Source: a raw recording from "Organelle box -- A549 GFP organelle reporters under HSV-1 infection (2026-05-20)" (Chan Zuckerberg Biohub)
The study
The archive films live A549 human lung adenocarcinoma cells, each well carrying one GFP-tagged organelle marker, either uninfected or given mCherry-tagged herpes simplex virus 1 (HSV-1) at MOI 3. This is one of 16 infected fields with this marker; 9 uninfected fields (well A4) are the control. Fields of one well may overlap and are not independent replicates.

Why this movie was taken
It is part of a systematic collection following organelles during infection; nobody chose it for what it shows. Four panels of one field: top left, GFP-VPS35 (retromer / endosomes), maximum projection that may not span the whole cell depth; top right, label-free phase reconstructed from brightfield, one plane; bottom left, the virus's mCherry, which fills infected cells, one plane; bottom right, Hoechst (DNA), one plane. Spinning-disk confocal, 0.349 µm per pixel. Eight frames, at 0, 3, 6, 9, 12, 15, 18 and 21 h after virus was added; cells can move, divide or detach unseen between frames. Fluorescence is shown at fixed contrast with gamma 0.7, and the brightest parts can saturate. Bleaching, drift and focus are not corrected.

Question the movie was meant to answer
Do the VPS35 signal, cell shape, nuclear DNA stain and viral mCherry change over 21 h after virus addition, and if so when and in which cells?

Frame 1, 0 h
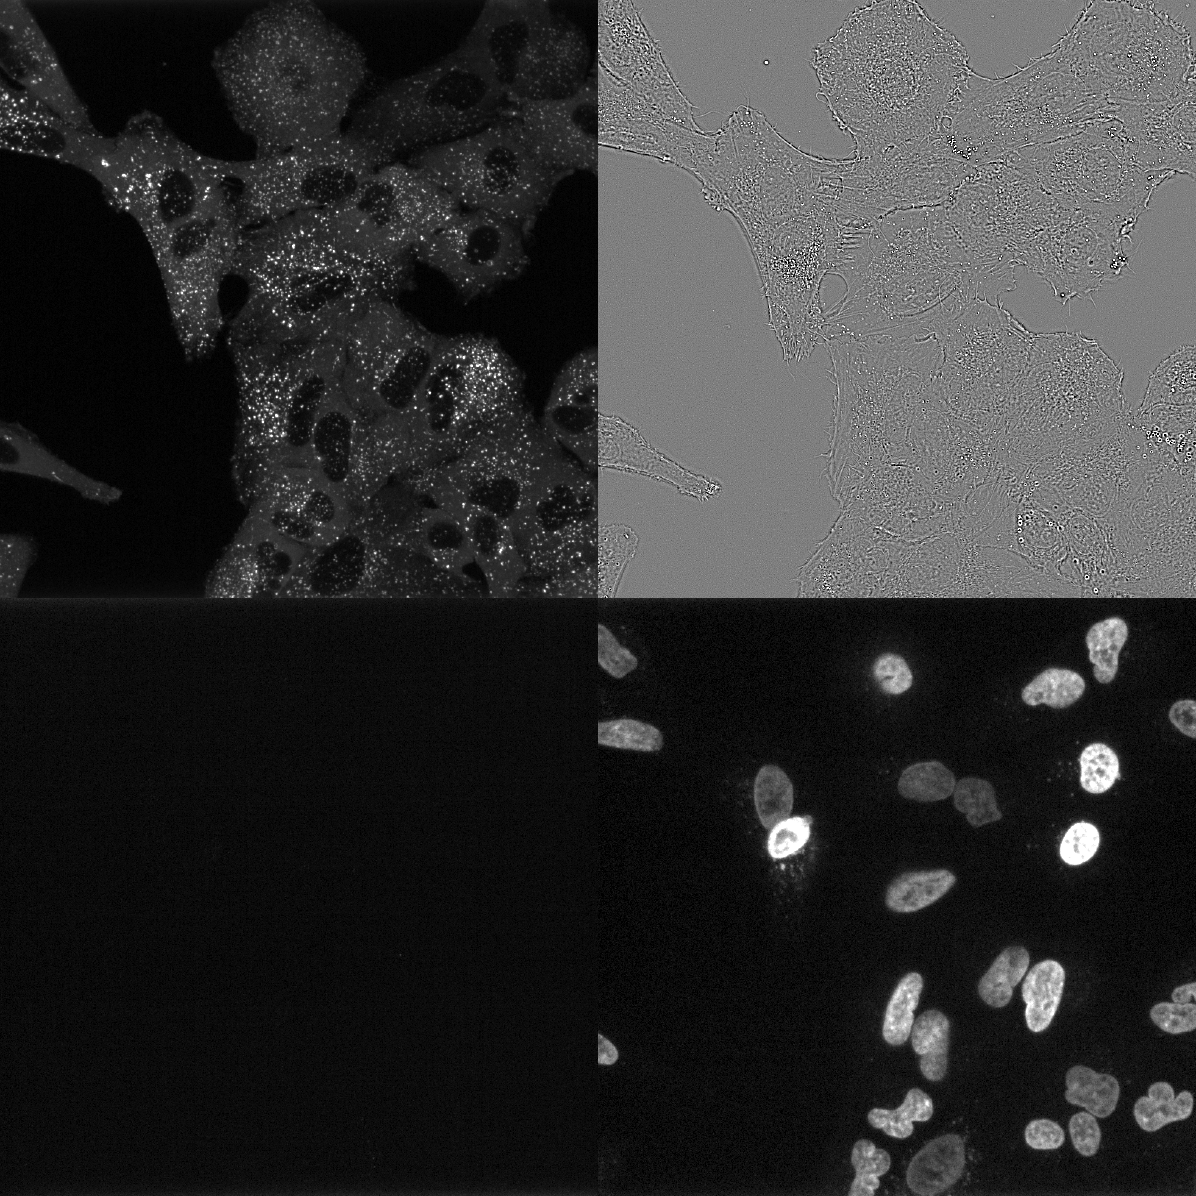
These A549 cells sort membrane cargo through endosomes, and retromer is central to that job. VPS35 is the scaffold of the trimer VPS26-VPS35-VPS29, which cycles between cytosol and endosome membrane and, in other work, returns receptors to the Golgi or plasma membrane and spares them from lysosomes. Both pools show here: GFP-VPS35 forms many discrete puncta, presumably endosomes, over a diffuse cytosolic haze that is largely excluded from nuclei. Cells differ already, some with bright puncta crowded beside the nucleus and others with fine, dim, scattered ones, so later changes must be judged cell by cell.

HSV-1 delivers its genome to the nucleus, replicates there and reorganises chromatin and membranes. The experiment asks whether endosomes, nuclei and cell shape change as viral mCherry appears.

At 0 h the cells look uninfected by that reporter: mCherry is at background, as expected before viral genes have had time to be expressed, although virus may already be bound. Cells are flat, spread and mostly joined in a patch with open edges. Most nuclei are oval with textured chromatin, but several are lobed and a few stain very strongly, one with Hoechst-positive specks nearby. This variation precedes any viral effect, and probably reflects ploidy, dye uptake or stressed cells.

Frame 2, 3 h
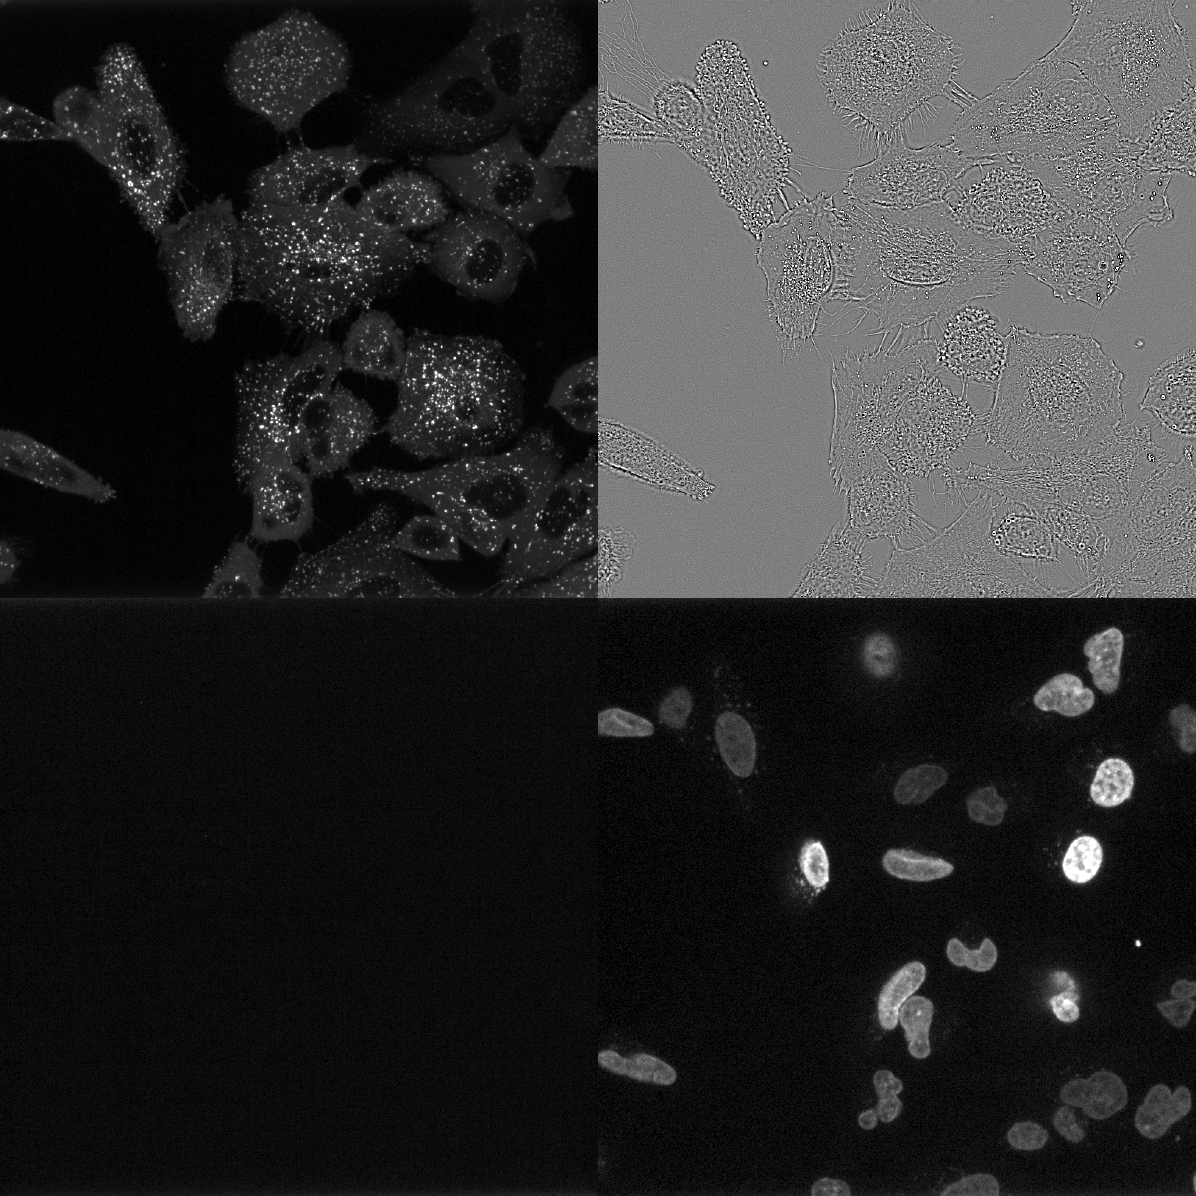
The cells are pulling in and loosening from one another while viral mCherry is still at background. The continuous patch has split into islands, with gaps spanned by thin strands, probably retraction fibres left where adhesions held as the edges withdrew. Cells now cover about 48% of the field instead of 60%, several are coarser in phase, and one has nearly rounded up. Contraction of actomyosin with loss of adhesion would do this. In two uninfected A4 fields the cells spread a little over the same three hours, so ordinary motility does not explain it. HSV-1 rounds cells in other work, and incoming or early viral proteins can act before a reporter accumulates and matures; handling peculiar to this well remains possible.

Retromer stays on endosomes: VPS35 puncta are nearly as dense as before, and in some large cells they now spread around the nucleus, probably following cell shape. Nuclei look mechanically affected too: one is bent into a horseshoe in the rounded cell, one shows a fold or crease, and another appears compact and lobed, partly out of focus. Most of the others keep smooth outlines, so this is not yet clear viral chromatin remodelling.

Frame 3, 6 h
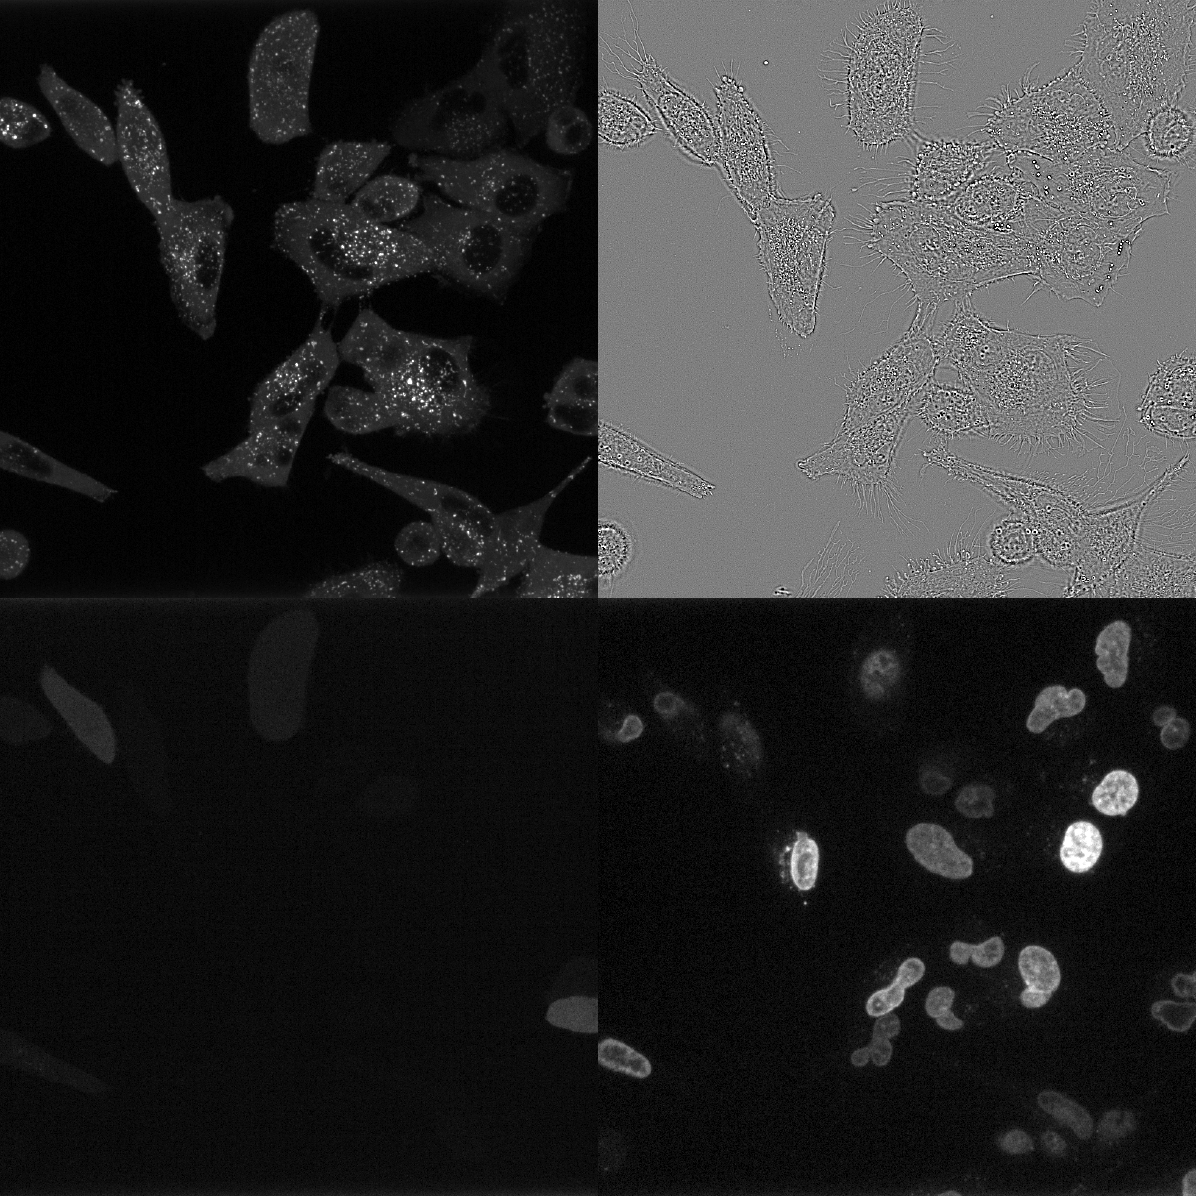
HSV-1 gene expression has now crossed the reporter's threshold in a minority of cells. mCherry is strongest in one cell at the right edge, clear in a slim cell and the isolated large cell near the top, and barely above background in a few others. That spread at one dose probably reflects differences in genome number, entry time and host state.

Several of these cells are reorganising their chromatin. In the strongest expresser Hoechst marks a rim around a dark interior, and the large upper cell's nucleus has dark voids. This fits viral replication compartments displacing host DNA, though the plane sampled could contribute. Nuclei also pinch into dumbbells in cells without visible mCherry, so deformation is not confined to reporter-positive cells.

Retraction continues, leaving fibres, and some mCherry-negative cells have rounded, so shape does not track the reporter. VPS35 puncta look finer and dimmer in the large upper cell, but remain bright in many others; cell thickness could contribute, and retromer loss is unproven.

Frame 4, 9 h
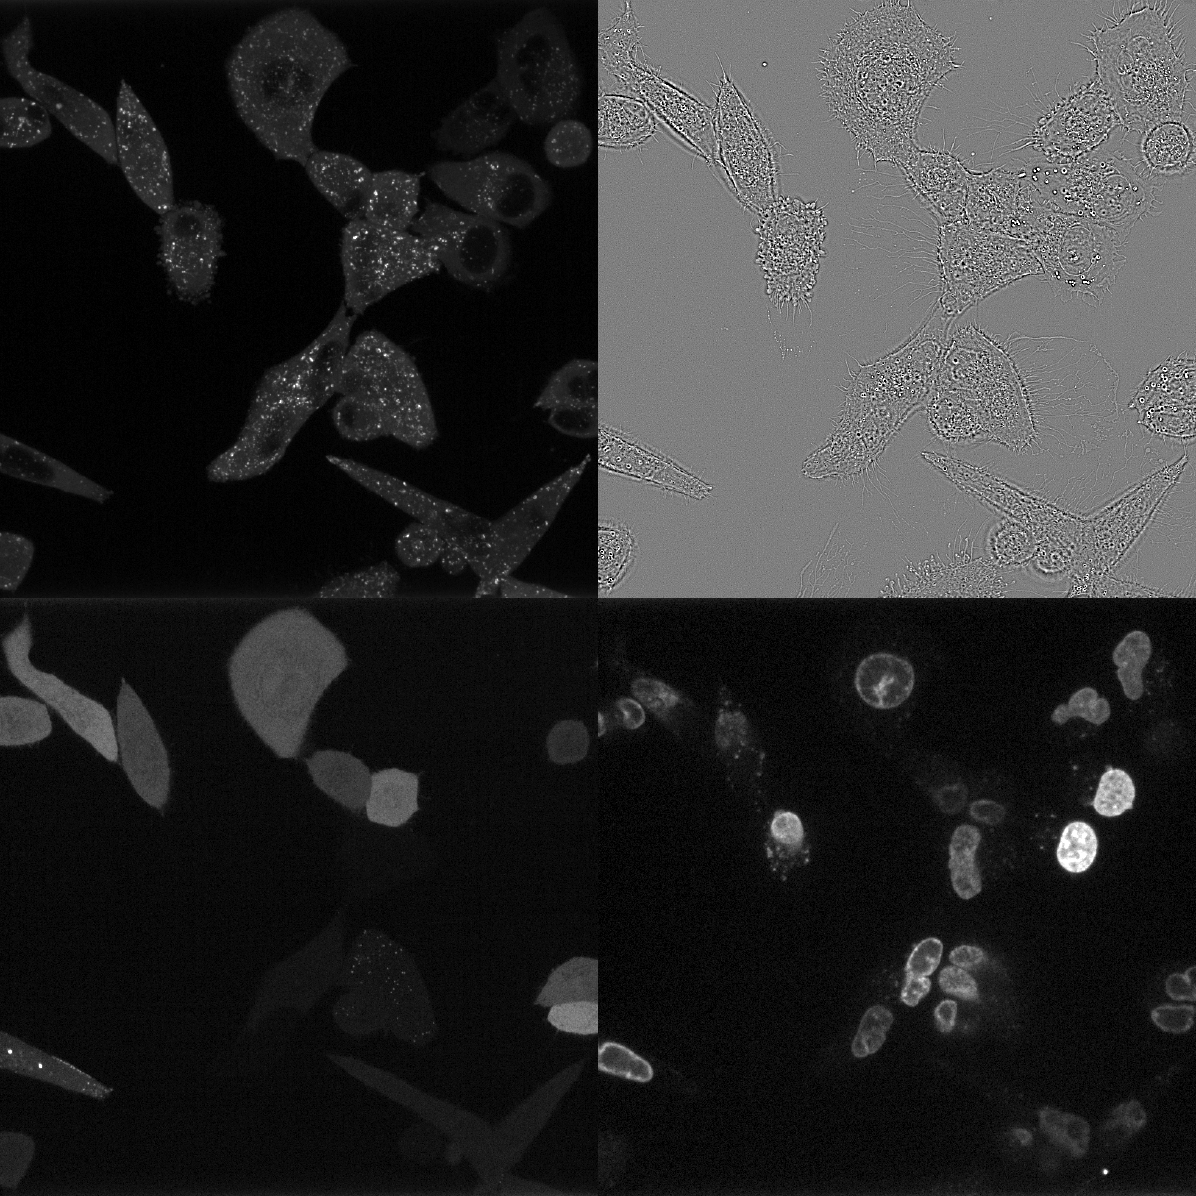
Viral gene expression is now accelerating and recruiting more cells. mCherry has climbed steeply in the large upper cell and the slim cells at upper left, and two small neighbours beneath the large cell now express it clearly. Lower cells are only beginning, which fits staggered infection, while the two nuclei with very strong Hoechst remain mCherry-negative and coarsely textured.

In the large upper cell, the nucleus has become round, with DNA in a thin rim and a central clump. Expanding replication compartments probably push host chromatin aside, strengthening the earlier reading. This cell also re-spreads to meet its neighbours, so infection is not driving uniform retraction.

The lower central cell withdraws a broad edge, leaving fibres, and its crowded perinuclear VPS35 puncta scatter and dim. Altered microtubule transport or the shape change could explain this. Its mCherry is faint and partly punctate, perhaps aggregates or lysosomal accumulation. One mCherry-negative cell has contracted into a knobbly mass, so stress or reporter-silent infection remains possible.

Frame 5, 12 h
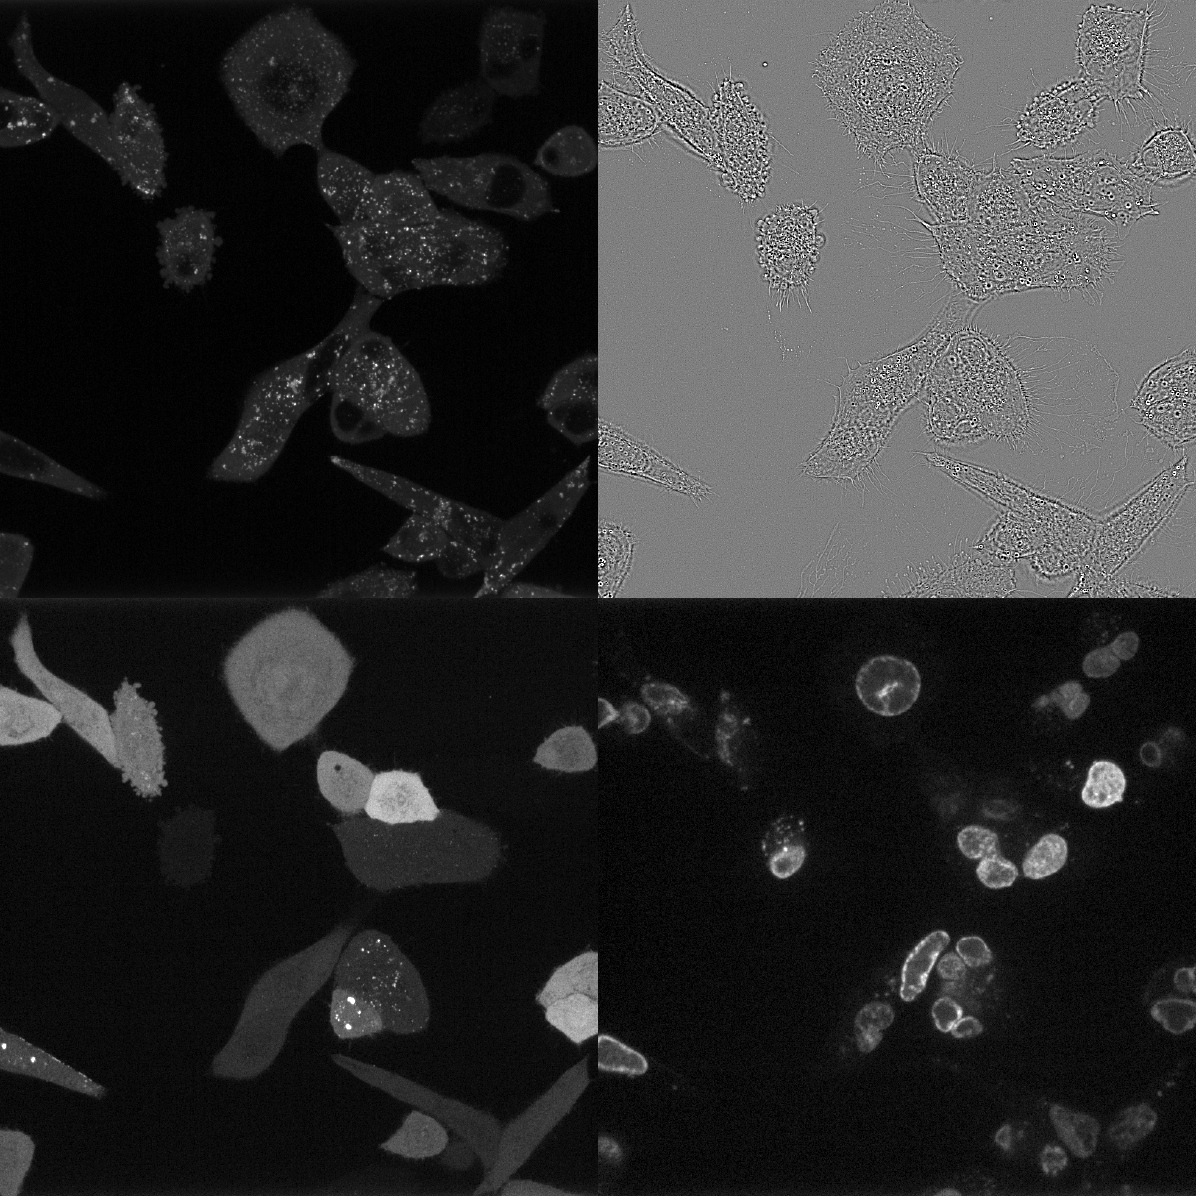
Viral gene expression has spread to most cells in the field, though a few at upper right stay dark. The knobbly cell left of centre now shows faint mCherry, so infection behind the reporter becomes likelier there. The spindle cell above it turns knobbly as its mCherry rises and its VPS35 puncta crowd at one end, suggesting cortical blebbing.

In the central group, a cell and its strongly Hoechst-stained neighbour have probably fused. At 9 h only one of them had faint mCherry and their cytosolic VPS35 differed; now both signals run across the two with no boundary. The neighbour's nucleus has lost about half its Hoechst while the central cell's own nucleus, pinched into two lobes, has gained nearly twofold. The other very bright nucleus nearby, in a separate cell, has not dimmed, so dye passing through a shared cytoplasm fits better than overlap or bleaching. HSV-1 glycoproteins on the cell surface can drive such fusion in other work [PMC8472851]. The small expressers above keep sharp borders, so fusion is not general.

mCherry foci brighten and coarsen in the paired lower cells, probably aggregates or lysosomes. Beside them a pinched nucleus is now elongated with rim-like DNA, consistent with chromatin displacement. VPS35 puncta persist, so endosomal retromer is not broadly lost.

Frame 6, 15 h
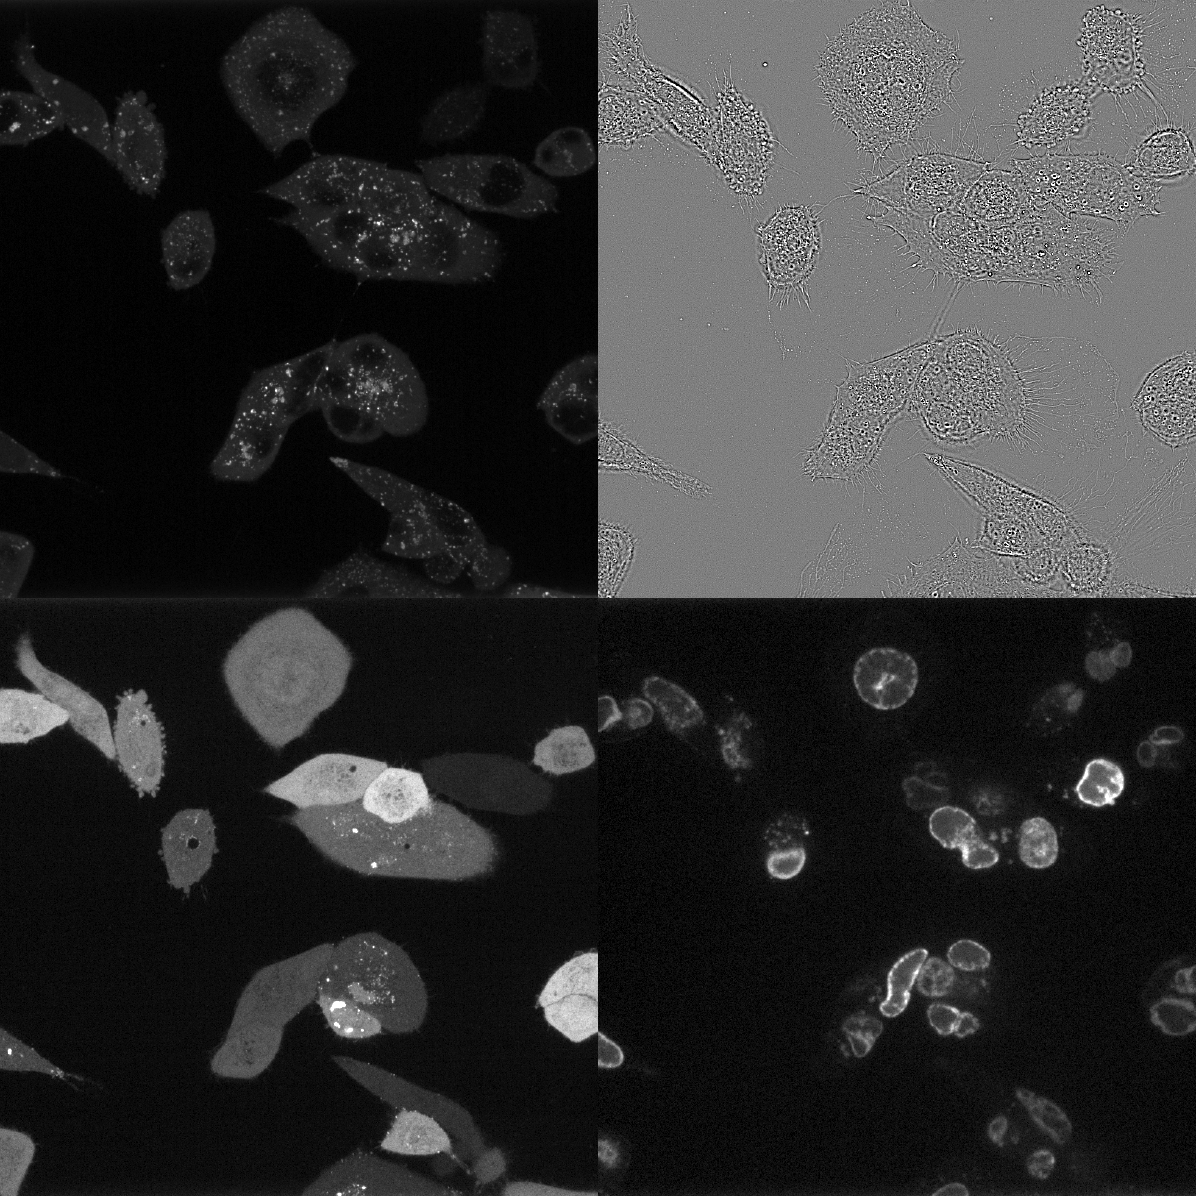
Viral gene expression is catching up in the late responders. mCherry climbs through the large central cell and the knobbly cell left of centre, but barely changes in the early large upper cell. To the right of the central cell, a previously dark cell crosses threshold faintly, and its very strongly stained nucleus changes from textured to rim-bright with a hollow interior. Its DNA therefore reorganises while reporter is still low, as expected if replication compartments are expanding.

The central cell keeps one smooth border and even mCherry around two nuclei, one of them pinched into two lobes. The formerly bright nucleus loses a little more Hoechst and now nearly matches its partner, as dye equilibrating in one cytoplasm would. That strengthens the case for fusion.

VPS35 puncta gather between these nuclei, and also beside the nuclei of the larger lower paired cell, where mCherry granules cluster in the same region. Endosomes and lysosomes probably collect near the microtubule-organising centre, though shared compartments are unproven.

The cell left of centre has lost most of its blebs and shows a dark vacuole ringed by mCherry. The elongated cell beside the lower pair has withdrawn its process, leaving strands. The lower-right spindle has vanished, leaving fibres; it probably retracted into the new rounded body nearby, which has comparable or higher mCherry, though detachment is possible.

